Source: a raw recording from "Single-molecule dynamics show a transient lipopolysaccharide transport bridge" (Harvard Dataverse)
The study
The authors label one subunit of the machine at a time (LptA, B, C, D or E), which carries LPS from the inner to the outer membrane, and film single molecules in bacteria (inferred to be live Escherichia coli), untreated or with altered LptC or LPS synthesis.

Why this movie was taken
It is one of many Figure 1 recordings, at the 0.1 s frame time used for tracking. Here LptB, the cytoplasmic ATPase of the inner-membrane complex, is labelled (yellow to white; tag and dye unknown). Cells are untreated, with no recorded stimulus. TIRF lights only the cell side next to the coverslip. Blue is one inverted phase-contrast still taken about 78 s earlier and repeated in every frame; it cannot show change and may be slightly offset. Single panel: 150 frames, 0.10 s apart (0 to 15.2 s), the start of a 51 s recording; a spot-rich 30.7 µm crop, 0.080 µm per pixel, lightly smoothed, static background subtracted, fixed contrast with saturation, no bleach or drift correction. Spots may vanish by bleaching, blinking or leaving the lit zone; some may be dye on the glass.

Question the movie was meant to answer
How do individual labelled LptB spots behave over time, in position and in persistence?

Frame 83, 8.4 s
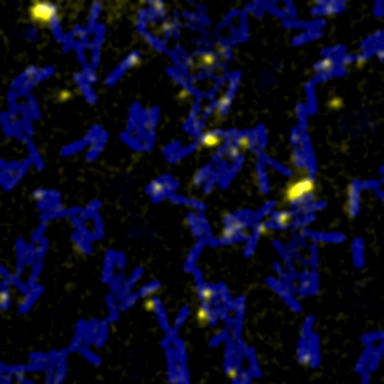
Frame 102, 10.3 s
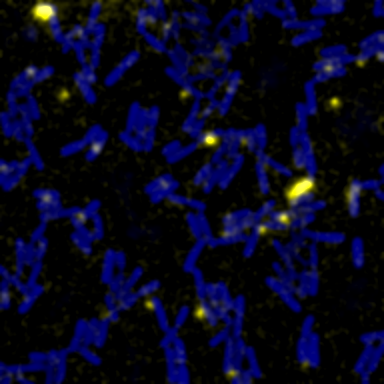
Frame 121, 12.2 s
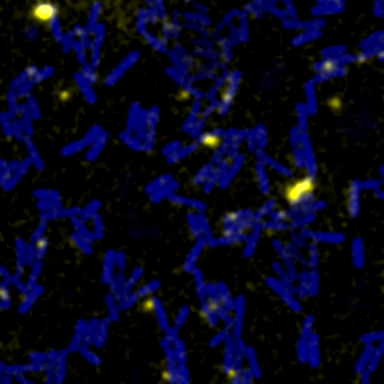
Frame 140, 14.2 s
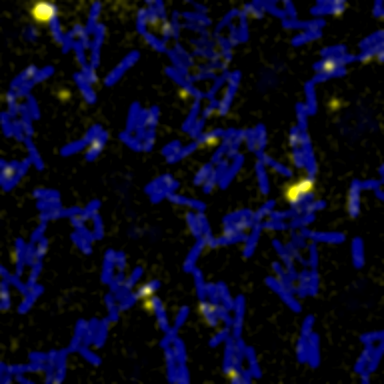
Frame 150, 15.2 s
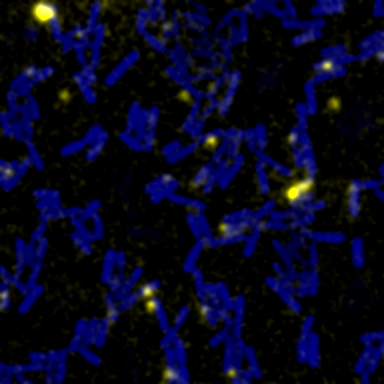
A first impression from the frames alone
A two-label LptB site separates, and one part trails away along the adjoining cell. Seen: the bright junction focus elongates at 12.2 to 12.5 s and is two foci about 0.8 µm apart at 13.0 s. At 13.4 and 13.9 s it has a faint tail running along the cell that extends away from the junction. By 14.2 to 14.3 s it is one focus of about the original brightness. The notes record the splitting but not the tail. Inference: one of two co-located complexes was released and drifted along its membrane while the other stayed, perhaps a bridge breaking with its neighbour as a fixed reference. Three blinking labels in a row could look similar.

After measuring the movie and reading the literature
A paused LptB spot leaves its neighbour
In one event, what looked like one bright spot splitting in two is an unmoving label and a second LptB spot that appeared beside it at about 6.6 s, stayed a third of a micrometre away for about five seconds, then moved off and dimmed; what held it there was not tested.

Two tests that the biology needs could not be run: LptD was not imaged, and no bridge-less or fixed-cell control was offered. A third, repetition, came out mostly within chance. What follows is therefore one event, described well, with its cause open.

The first reader saw a bright LptB focus at a cell junction split and trail away. The split and tail are real; the history is different. One emitter, A, stays at the same place in all 150 frames. Spots lying outside any cell also last the whole movie at similar brightness, so A may be dye on the glass rather than a transport complex. The focus became bright only at about 6.6 s, when a second emitter, B, appeared beside it. Within half a second B settled 0.34 µm from A and stayed for 5.2 s with a scatter of 33-39 nm, slightly more than the fit gives for a motionless spot. That distance is far larger than one bridge, so the pair was not one two-label site for most of its life. Display saturation hid this; saturated pixels were masked, and simulated pairs are recovered without bias.

At frame 124 B lay between its two positions, and a model of fixed blinking spots fits that frame badly (residual 16.3 against 8.6) and frame 129 also (14.2 against 9.5); elsewhere the two models are about equal. B's brightness was conserved over the 0.48 µm jump. A moving particle is the better reading. It then dimmed and became the tail, which rises and falls while a mirrored control region stays dark. Brightness is lost at that stage, by blur, bleaching or exit from the lit zone.

An inner-membrane LptB particle that is still for about five seconds and then moves is what a transient bridge predicts; my memory of the source abstract gives 5-10 s. I could not open that paper, though a paper I opened cites it for bridge lifetime in vivo (PMC12498426). Sticking to the glass or another tether would look alike, and the phase image is offset by a few pixels, so neither spot can be assigned to a cell.

Similar pause-and-leave tracks were found in 4 of 5 other movies, but only one movie exceeds what independent fixed spots give, and its example that I viewed is not clean. Two others look like splits by eye. I rate this a corrected example of behaviour that the source title already describes. The short second hold after the jump is a single instance and not evidence of rebinding.

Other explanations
1. Two co-located complexes, one released (first reader), about 5%. Against: B came 6.6 s into the movie and lay 0.34 µm from A in frames 73-123. For: frames 66-68 could not separate them.
2. Separate fixed emitters blinking, about 8%. For: in frames 125-128 and 131-137 fixed positions fit about as well. Against: frames 124 and 129, and B1 off with B2 on at equal volume in the same frame.
3. Whether B diffused in, perhaps from the spot at about (195, 131) seen in frames 44-60, or switched on: undecided; frames 61-64 show no firm path.
4. A is dye on the glass rather than a complex: at least as likely as not. Off-cell spots at (335, 102) and (64, 95) also last all 150 frames at similar brightness.
5. B's pause is sticking to the glass or another tether: not excluded by anything measured.
6. Drift, focus or processing artefact, under 3%. Drift is at most 0.4 px. Smoothing, 2x enlargement and static background subtraction cannot move one spot while A stays; saturation hid the A-B separation in frames 66-124 and made them look like one focus.

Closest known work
Nearest opened on method: PMC5147803 (search terms): single-molecule tracking of TonB and FepA in live E. coli, confined to about 0.27 and 0.18 µm radius; similar approach, but a different machine and confinement rather than dwell and release.
Nearest opened on subject: PMC12498426 (search terms): in vitro LptB2FG-LptC; cites the in vivo bridge lifetime; no tracking of its own.
PMC10842706 (tried, not openable): same data and theme.
PMC11458178 (search terms): LptB2FG dynamics by spin resonance; no live tracking.
PMC10794137, PMC13742822, PMC12738788 (opened at search terms): nothing on live bridge dynamics matched.
PMC9997658 (abstract only): method for immobile-diffusive switching.
Left as new: nothing established; only one four-frame hold after the jump.

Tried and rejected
- First crop missed the spot; redone in a check.
- Fit with A's amplitude free and B's width free traded A against B in saturated frames; A then fixed and checked by simulation with assumed noise.
- Fixed blinkers: fail at frames 124 and 129, not elsewhere.
- Tail as constant cell background: rejected, it rises and falls.
- Repetition: the search count was mostly within chance, so my earlier statement that the event is ordinary for the data set is withdrawn.
- Unsmoothed raw data were not available.

